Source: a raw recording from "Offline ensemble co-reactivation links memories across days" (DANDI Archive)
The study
The authors image neurons in dorsal CA1 of the mouse hippocampus, with EEG and EMG, to ask whether reactivation of neuron groups after learning links memories formed on different days. Mice explore a neutral chamber, get weak or strong foot shocks in a different chamber two days later, then are tested in the shock, neutral and a novel chamber; home-cage periods are also imaged.

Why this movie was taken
It is one of many session recordings, not chosen for what it shows. Wild-type adult male mouse Ca_EEG3-4, freely moving in a grid-floor chamber, receives the second of three weak (0.25 mA, 2 s) shocks a minute apart, here at 14.8 to 16.8 s. Neurons express GCaMP6f (AAV1-Syn), brighter when calcium rises with firing; one-photon head-mounted Miniscope through a GRIN lens. Left: fluorescence, vessels dark. Right: dF/F against each pixel's 25th percentile in this clip, -3.9% (black) to +38.6% (white). Clip 0 to 57.75 s, 173 frames, each averaging 10 raw frames (about 0.33 s), so brief events are blurred. Pixels binned 2x2; no motion or bleaching correction, so brain movement can outline vessels. Scale not recorded; view may be rotated or mirrored. Freezing and body movement were scored from a separate behaviour video.

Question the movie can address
Which cells are active before, during and after the shock, and does activity or image position change around it?

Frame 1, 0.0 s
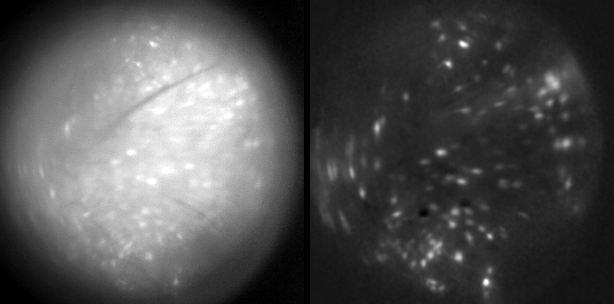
Dorsal CA1 is a thin sheet of densely packed pyramidal cells with scattered interneurons, and the synapsin promoter can drive GCaMP6f in both. Pyramidal cells normally fire sparsely, with subsets signalling place and context. Inputs from CA3 and entorhinal cortex drive them, local inhibition limits how many fire together, and arousal and movement shift the whole network. Spikes open calcium channels, and GCaMP6f brightens quickly but fades over hundreds of milliseconds, so each bright soma reports recent firing rather than single spikes. The coming shock tests which cells an aversive event recruits or silences, the kind of activity that could later help tie this chamber to fear.

The mouse has already had one shock, about 45 s earlier, so this is not a naive baseline. Many cells are active now: dozens of somata stand above their own baseline, gathered near the edges of the field and sparser in its centre, while many other labelled cells stay quiet. This could be a brief population burst or activity tied to movement; one frame cannot tell. The two dark spots are probably cells more active later in the clip, since each pixel is compared with its own baseline, though tissue displacement could contribute. Streaked somata near the margin probably reflect lens distortion.

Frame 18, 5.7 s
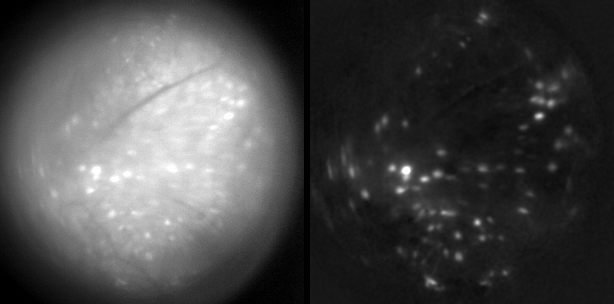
CA1 is passing activity from one subset of cells to another, nine seconds before the shock, so this turnover belongs to ongoing behaviour or internal state. Much of the population active at the start dims within the first one to two seconds. A small group in the right-centre of the field lights up together from about 1.3 s, its leading cell holds a plateau for roughly a second, then fades to about half by 3.7 s. The plateau suggests that firing continued for a second or so; the fade alone does not, because cells in this recording commonly take one to two seconds to lose half their signal. Next, by 4.7 s, a very bright cell and several neighbours switch on left of centre and stay active at 5.7 s, along with a cluster at the upper right.

Neighbouring cells change independently while the vessel barely shifts, so displacement cannot explain this. Place or movement coding could, but the mouse's position is not shown. The two dark spots return to background, one by 3.7 s and the other by 5.7 s, consistent with cells recovering from low calcium.

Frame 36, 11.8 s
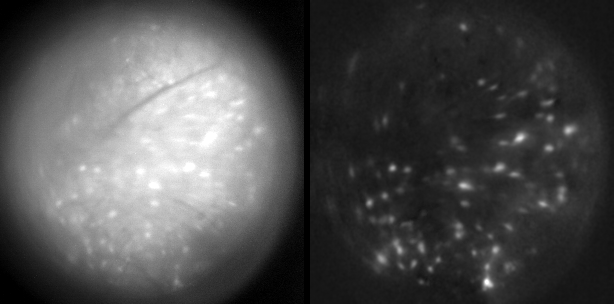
CA1 keeps replacing its active cells, and by 11.8 s a largely new set is firing three seconds before the shock. The very bright cell left of centre stays at or above the display ceiling until about 8.4 s, then falls steadily to less than half by 10.7 s; the neighbour touching it peaks earlier, at 6.0 to 6.7 s. More than four seconds at the ceiling needs repeated firing, whereas the final fall is no slower than many cells here show, so it could be indicator decay or tapering firing. The upper-right cluster fades too. At 11.8 s another adjacent neighbour outshines the bright cell, so even adjacent cells carry separate signals, as expected if each integrates its own inputs.

A group near the lower-left margin appears together by 10.7 s. Brain movement adds the fine ripples across the field then, but the cells remain and brighten at 11.8 s after the ripples clear, supporting real calcium rises. Right-centre cells and a bright one at the lower edge join them. Changing position or movement could drive this turnover; anticipation of another shock is possible but untested here.

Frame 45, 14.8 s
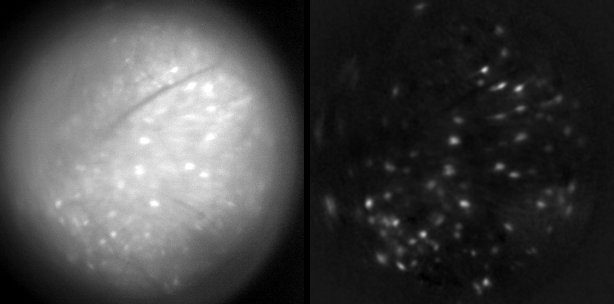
CA1 goes through a brief surge in one group of cells and is already quietening as the shock begins. The lower-left group climbs together to a peak near 12.8 s, with a diffuse glow between somata that probably combines active neuropil and out-of-focus cells. It then fades over about two seconds, consistent with firing tapering off while GCaMP6f decays. Shared input or release from local inhibition could synchronise it, but the movie cannot separate these.

Other cells keep their own timing. A central cell rises sharply between 12.1 and 12.8 s, with a faint process-like streak beside it, then dims slowly. Cells beside the large vessel brighten from 13.4 s onward, and by 14.8 s another central cell lights up as its neighbour stays dim. The vessel barely moves, so displacement cannot explain this.

No field-wide response is visible at 14.8 s. This frame reaches only the shock's onset, so the cells that brightened earlier cannot be called shock-driven.

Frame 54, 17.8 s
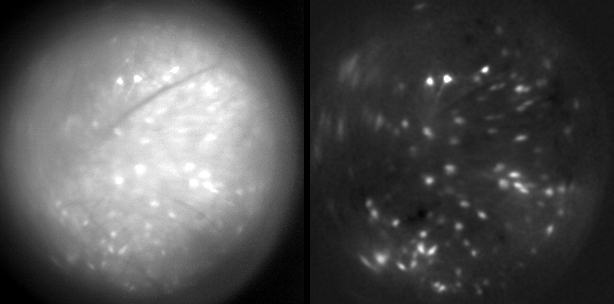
CA1 answers the shock period with staggered recruitment of some cells while others fade, rather than firing as a whole. The number of active somata is low at 15.4 s, well into the shock, and by 18 s it has risen by roughly half or more, but only to about the level of the surge near 12.8 s. By 15.8 s two quiet cells above the large vessel switch on and a tight lower-left cluster strengthens. The pair climbs through the shock to the display ceiling by 16.8 s and is still there at 17.8 s, after the current has stopped, so firing probably continued. Faint streaks leading from the pair may be dendrites filling with calcium.

A left-of-centre cell peaks near 16.8 s and then dims, while a right-centre cluster begins to rise just as the shock ends and is complete by 17.8 s. Several cells beside the vessel and one central cell fade meanwhile, and a dark patch at lower left deepens, possibly reduced activity.

Ripples around 15.4 to 16.1 s suggest slight brain movement, but the new cells outlast them. The behaviour record scores little body movement until about 17.3 s, so running is an unlikely cause of the first recruits; arousal or the shock itself could be. Since turnover also occurred beforehand, one shock cannot establish cause.

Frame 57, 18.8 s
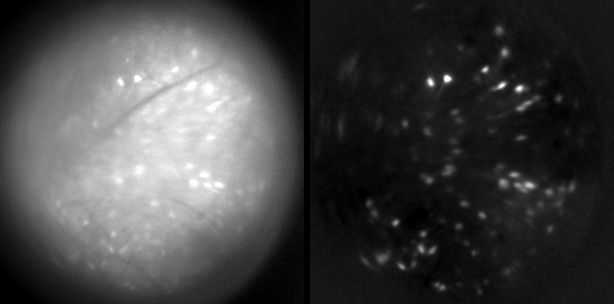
CA1 is shedding much of the activity that accompanied the shock while a smaller set of cells takes over, one to two seconds after the current stopped. The lower-left cluster and the left-of-centre cell fade gradually, as expected if firing has tapered and GCaMP6f is decaying. Meanwhile two cells above the far end of the large vessel switch on by 18.5 s, and one beside it brightens stepwise to become one of the strongest by 18.8 s. The right-centre cluster stays active, with one member gaining. The mouse's scored body movement nearly triples from about 17.3 s, so these late cells may reflect movement, a new position or arousal rather than direct shock input.

The pair above the vessel remains bright although its dendrite-like streak fades, so somatic calcium outlasts that signal.

The background also drops at 18.8 s, by about 3% in a single frame and equally in every part of the field. GCaMP6f in the cells does not fade that fast, so this is most likely a change in excitation light rather than quieter neuropil, and the wider dark patch need not mean that local cells were newly silenced.

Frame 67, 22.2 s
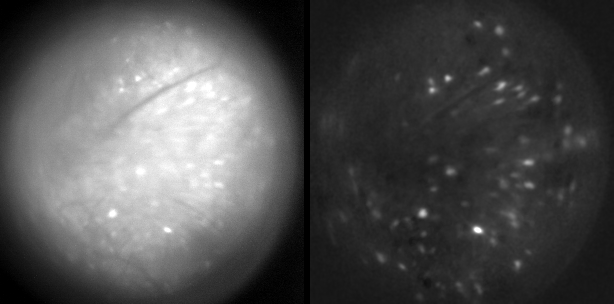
CA1 is handing activity on again, four to five seconds after the shock ended, while the mouse is scored as moving. The pair above the large vessel dims stepwise, as does the right-centre cluster, over two to three seconds. Cells here often take one to two seconds to lose half their signal, so this fits indicator decay after firing stopped, with or without a tapering tail of spikes. A lower-right cell switches on by 19.8 s and fades by 22.2 s, while a lower-centre cell turns on at about 20.8 s and becomes the strongest in the field. Beside the fading pair, a separate neighbour appears from 21.8 s. Position, movement or arousal could select these cells.

A lower-left cell also turns on by 20.5 s and strengthens, within the earlier dark patch. The core of that patch was therefore, at least partly, a pause in a cell that is often active.

The background brightens across the whole field in one step at 20.8 s and stays up to 22.2 s. An equal rise everywhere suggests more excitation light rather than newly active neuropil. It cannot explain neighbours changing in opposite directions.

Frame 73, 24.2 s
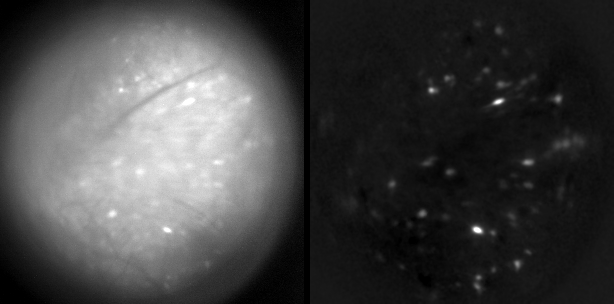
CA1 activity is narrowing from a broad set of cells to a few strongly active ones, seven to nine seconds after the shock ended. A cell just below the far end of the large vessel climbs stepwise from 22.2 s to about 23.5 s and stays very bright, with a thin streak from its soma that is probably a dendrite. This ramp suggests repeated firing rather than one short burst. The lower-centre cell has now stayed bright for about three seconds, so it too has probably kept firing.

Others are briefer: a blurred right-margin group peaks near 22.5 to 22.8 s, a lower-right cell near 23.2 s, and both then fade. A left-of-centre cell becomes clear only at 24.2 s.

The diffuse glow peaks at 22.5 s, then falls steadily, so its recovery was short-lived. Falling shared input to the neuropil could explain this, as could focus or blood volume, but neither would brighten selected cells meanwhile.

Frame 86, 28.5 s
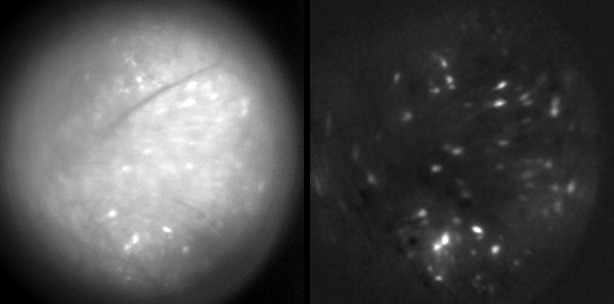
CA1 thins out further and then broadens its active set again: the fewest cells are active at about 25 to 26 s, eight to nine seconds after the shock ended, and recruitment follows from then to 28.5 s. The lower-centre cell stays bright throughout, now more than seven seconds after switching on, which needs continued firing. A neighbour, faint at 25.5 s, becomes very bright by 27.2 s with a surrounding glow, then dims.

A lower-left group brightens at 26.2 s, weakens at 27.2 s, then recruits more members; two dominate by 28.5 s. This waxing and waning suggests separate bouts of firing. The glow around them probably mixes neuropil and out-of-focus cells.

The cell below the vessel's far end dims until about 27.2 s, then partly recovers as a neighbour joins it; a right-sided group also appears by 27.9 s. Shared drive or weaker inhibition could bring these groups up together, as could a change of place or movement. Such late, staggered recruitment argues against a simple direct shock response, but cannot exclude lingering arousal.

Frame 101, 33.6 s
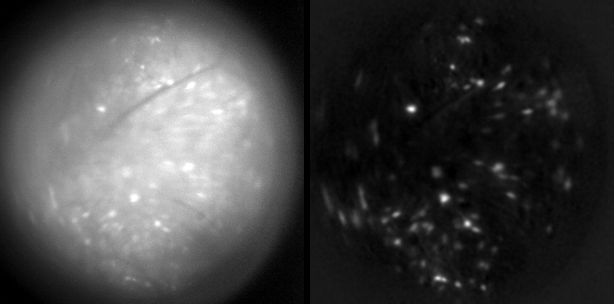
CA1 replaces most of its leading cells about 12 to 17 s after the shock ended, with the largest change between 30.9 and 31.9 s. The two lower-left cells that dominated at 28.5 s dim over one to two seconds, while nearby cells brighten in staggered fashion through 30.9 s. The lower-centre cell weakens steadily from about 29.5 s until an adjacent cell outshines it by 32.9 s, so its long bout of firing is probably ending after about ten seconds.

By 31.9 s, a cell beyond the near end of the large vessel and another below the centre are very bright, and both persist to 33.6 s, suggesting continued firing. Left-margin cells join them; cells just above the vessel follow by 32.9 s as those below its far end weaken. The number of active cells climbs meanwhile, although the mouse's scored movement drops sharply at about 31 s. A new bout of running is therefore not the trigger; stopping, a changed position or an internal shift could be.

Ripples at 30.9 to 31.2 s show brain movement, yet the new cells outlast them. The background drops by about 4% across the whole field at 33.6 s while many somata stay bright; such an equal, one-frame step is most likely a change in excitation light, not silencing.

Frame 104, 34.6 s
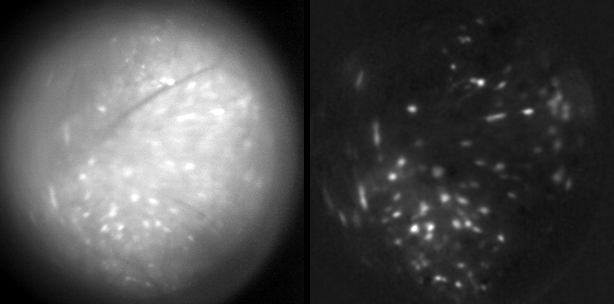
CA1 recruits a lower-left group almost together, about 17 to 18 s after the shock ended, while the cells that led at 33.6 s wind down. Two adjacent lower-left cells strengthen at 33.9 s and become very bright by 34.2 s. Around them, neighbours join over the next frames: one left-of-centre cell appears at 33.9 s, its partner follows at 34.2 s, and both strengthen to 34.6 s. Such near-synchrony within a second suggests a shared excitatory input or a brief release from local inhibition, perhaps tied to movement or place.

The cell beyond the near end of the large vessel and the one below the centre dim stepwise, so their firing is probably tapering. Elsewhere, two cells below the vessel's far end brighten, so recruitment is not confined to the lower left.

The diffuse glow returns, strongest around the recruited cells. That local pattern favours active neuropil and out-of-focus cells over a uniform focus or blood-volume change, although the faint vessel outline suggests slight displacement.

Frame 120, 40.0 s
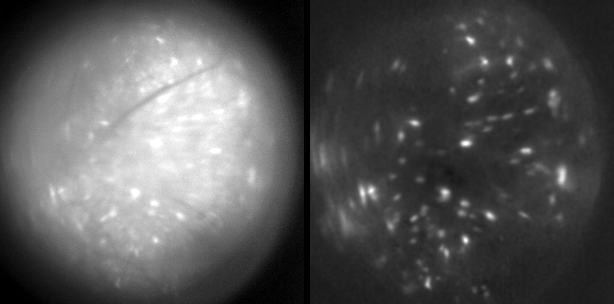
CA1 reaches its broadest activity so far about 18 to 21 s after the shock ended, and only then thins before a partial recruitment at 40.0 s. The two cells that led at 34.6 s have dimmed by 35.6 s, but the surge around them keeps growing: more lower-left cells join and roughly 40 somata are active across the field at 35.3 to 35.9 s, more than in the surge before the shock. Above the first leaders, an already active neighbour becomes the brightest cell, alongside a left-margin cell and an upper-right group. The neighbour and the left-margin cell stay at the display ceiling for two to three seconds, so they probably kept firing. The mouse is scored as mostly still, freezing at 35.0 to 35.5 s, so running does not explain the surge; input shared during immobility could.

A cell just below the large vessel is bright by 37.3 s and stays active. The population shrinks by about a third to 38.9 s. Then cells above the vessel and near its near end light up, as do a right-margin cell and one beside the persistent left-margin cell. A central cell that had faded brightens again, suggesting a second firing bout.

The background also jumps at 40.0 s, equally across nearly all the field, so most of that brightening is probably excitation light; only a small excess at the left margin may be neuropil.

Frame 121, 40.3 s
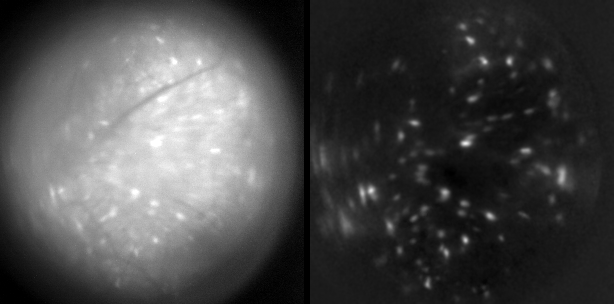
CA1 adds a few new cells about 23.5 s after the shock ended, while most of the cells recruited by 40.0 s go on firing much as before. A cell touching the brightest central soma switches on, a small cluster left of centre appears together, and an elongated cell beside the bright right-margin cell strengthens. These cells rise against a field-wide dimming, so they have probably just fired. The touching pair again shows close neighbours following separate inputs.

The dimming itself says little about the neurons. The background falls by four to five percent in a third of a second, by nearly the same amount in active and quiet areas, which simply undoes the one-frame brightening at 40.0 s. That is faster than the cells here lose their GCaMP6f signal and too even for local neuropil, so a change in excitation light is the likeliest cause. Once it is allowed for, the bright central and left-margin cells have lost only a few percent of their signal above background. One frame cannot show whether the new cells will sustain their firing.

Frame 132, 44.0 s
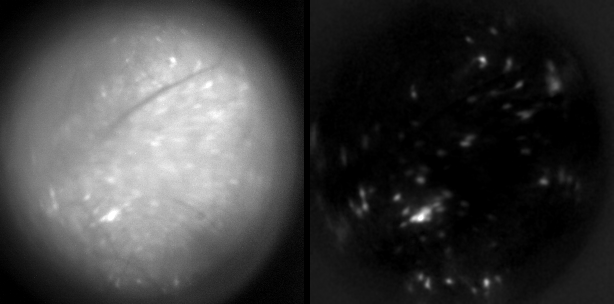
CA1 concentrates its activity in a tight lower-left group about 25 s after the shock ended, while much of the scattered population active at 40.3 s winds down. A few of its cells emerge faintly by 41.0 s, more join by 41.6 s, and the group becomes intense by 42.3 s. Flanking members then weaken while its core stays very bright through 44.0 s, so some cells probably kept firing longer than others. The mouse is scored as freezing from 41.6 to 42.7 s, just as the group rises, so movement is not driving it; excitation or weaker inhibition arising during immobility could. The merged core prevents a reliable cell count, and a glow confined to the group suggests active neuropil and out-of-focus cells.

Elsewhere, a cell above the large vessel's near end peaks near 42.3 s and fades, cells below its far end brighten, and several along the lower edge are active by 43.3 s. Of the cells new at 40.3 s, the one touching the central soma fades, then reappears at 44.0 s, suggesting a second bout.

The background falls at 41.3 to 41.6 s, recovers by 42.3 s and falls again by 44.0 s. These dips are shared by the whole field and mostly equal, so they point to excitation light rather than general silencing.

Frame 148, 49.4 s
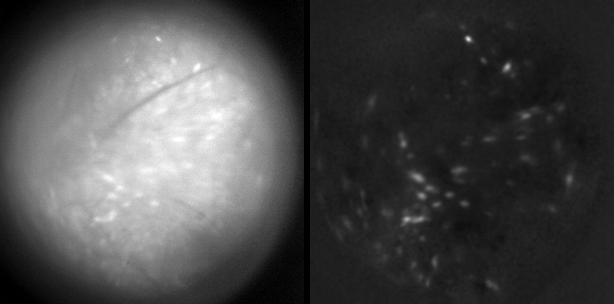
CA1 lets the tight lower-left group subside, revives it briefly with new neighbours, then falls quiet about 31 to 33 s after the shock ended. The group's core fades from 44.0 to 45.7 s, becoming a string of separable cells. By 46.7 s parts of it rebrighten as a very bright cell above it and several neighbours toward the centre join within about a second. This local surge, just after scored freezing ends at 46.0 s, suggests shared excitation or weaker local inhibition, perhaps with resumed movement or place. Most of its members dim over the next two to three seconds, but individual timing differs: one cell between the bright cell and the core is clear only at 49.4 s, and the core's leading cells shift.

Elsewhere, a central pair peaks near 44.7 s and fades, lower-edge cells weaken, and two cells above the large vessel become prominent by 49.4 s. Across the whole field, however, few somata remain active at 48 to 49.4 s, about as few as at the earlier trough near 25 s.

The background, low across the field since 44.0 s, returns toward its baseline by 49.4 s. Such an even rise fits excitation light or another field-wide change better than local recruitment, especially as the surge's somata are dimming.

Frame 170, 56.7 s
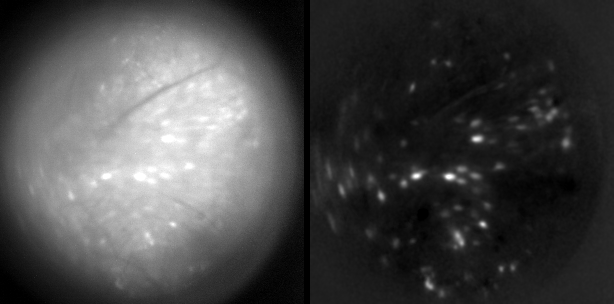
CA1 exchanges its active cells faster at about 50 to 51 s than at any earlier time in the clip, and then hands activity to a row of central cells, about 33 to 40 s after the shock ended. By 50.7 s the lower-left chain weakens while other lower-left cells, an upper-right cluster and a lower-centre cell brighten. The lower-centre cell peaks near 51.2 s and then fades, as a central cell with a tail, probably a dendrite or an abutting soma, becomes very bright. Its left neighbour is on by 53.0 s and outlasts it, staying intense through 56.7 s, which suggests continued firing.

A right-centre cell strengthens by 53.7 s and persists, and a left-side cell peaks near 55.6 s. By 56.7 s a cell lights up again where the chain's brightest member had been, probably a second bout, and a lower-centre cluster joins. The dark spot beside the former core is a site that was repeatedly active earlier, including with the core at 43 to 44 s; since 51.4 s it has sat below its own baseline, so its cell has probably paused.

Faint vessel outlines indicate slight movement, but neighbours change independently. Turnover like this also preceded the shock, so changing place, movement or arousal explains it as readily as a lasting shock effect.

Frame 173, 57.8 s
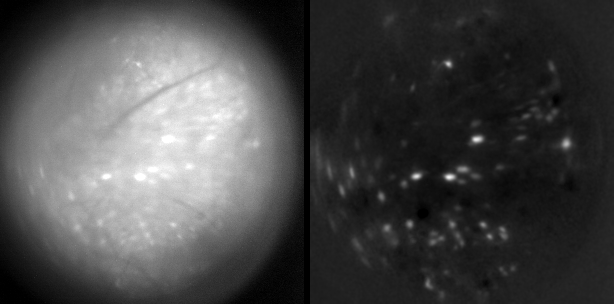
CA1 recruits a scattered band of lower-field cells in under a second, about 41 s after the shock ended, while its strongest central cells keep their signal. A cell below the persistent dark spot appears faintly at 57.1 s and is clear by 57.4 s, together with a pair toward the lower right. A small cluster between them and a cell farther left join by 57.8 s. This staggered onset suggests a rising shared input or weakening inhibition reaching cells at slightly different times. The lower-centre cluster dims meanwhile, fast enough for GCaMP6f decay after firing stopped.

The two brightest cells of the central row and the right-centre cell barely change, so they are probably still firing. A right-margin cell and one above the large vessel strengthen as several upper-right cells fade. Slight movement outlines the vessel at 57.4 s, but the recruited cells remain after it clears.

The clip ends with turnover much like that before the shock, and without behaviour or repeated trials, these late changes cannot be assigned to it.

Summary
CA1 carries information in small, changing subsets of cells, which CA3 and entorhinal inputs drive and local inhibition keeps sparse. GCaMP6f showed this turnover throughout the clip. Dozens of cells were active at 0.0 s, many of them dimming within two seconds. New sets followed by 4.7 and 11.8 s, and a lower-left group peaked near 12.8 s, before the shock.

During the shock (14.8 to 16.8 s) a pair above the large vessel and a lower-left cluster strengthened, while cells beside the vessel faded by 17.8 s. A right-centre cluster rose as the current stopped. Active cells then dwindled to very few at 25 to 26 s. They changed leaders near 31 s and reached their greatest number, roughly 40, at 35.3 to 35.9 s. A tight lower-left group surged at 42.3 s and again at 46.7 s, the field quietened by 48 to 50 s, and central cells dominated by 56.7 s as lower-field cells joined at 57.8 s. Some bouts lasted several seconds, so those cells probably kept firing. Repeated background steps of 2 to 5% were mostly equal across the field and probably come from excitation light, not neuropil. Shared input, weaker inhibition, place and arousal could all contribute; scored movement did not track the number of active cells closely.

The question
Partly. The movie shows which cells were active before, during and after the shock. The pair above the vessel climbed from 15.8 s and was still bright at 17.8 s, while other cells faded. Active cells rose by roughly 40 to 90%, depending on threshold, from 15.4 s to 18 s, but only to about the level of the 12.8 s surge. Turnover at the shock was ordinary for the clip; the fastest changes came near 11 and 50 s, and the same mouse's neutral-chamber recording, without shocks, showed similar rises and turnover. Shock-driven cells therefore cannot be identified from one trial. Stronger shocks in trace conditioning raise bulk CA1 calcium for about 20 s [PMC10875141]; here the number of active cells fell instead. Movement was scored low until about 17.3 s and then rose, so running is an unlikely cause of the first recruits but may shape later ones. Image shifts around the shock were slight, smaller than those near 11 and 31 s, and the vessel shows no lasting shift. Memory linking is not tested here.

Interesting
1. Lower-left cells repeatedly surged within about a second (12.8, 28.5, 34.9, 42.3 and 46.7 s), yet mostly different cells took part; only the last two surges clearly shared members. Over the whole clip, somata a little apart were no better correlated than distant ones. Shared wiring within the patch is therefore not supported, and brief common input to changing subsets is a guess. The surges at 12.8, 34.9 and 42.3 s fell in or beside scored freezing, perhaps by chance. Test: align extracted traces to EEG ripples and immobility across all sessions.

2. One lower-left site was dark at 0.0 to 2.7, 17.1 to 19.8 and from 51.4 s, but held a bright signal in at least five bouts between (near 6, 22, 29, 35 and 43 s). It looks like an often-active cell that pauses, perhaps an interneuron or a pyramidal cell firing in bouts. I am moderately confident it is one cell, and unsure of its type. Test: motion-corrected traces and interneuron-specific labelling.

3. The sets active at 0.0 and 57.8 s overlapped weakly (pattern correlation about 0.15), yet more than nearly all other pairs of moments over 30 s apart. This could be an ensemble returning with a place or behavioural state. Confidence is low, since it is one pair. Test: register cells, measure pattern similarity across sessions, and compare it with tracked position, running and immobility.

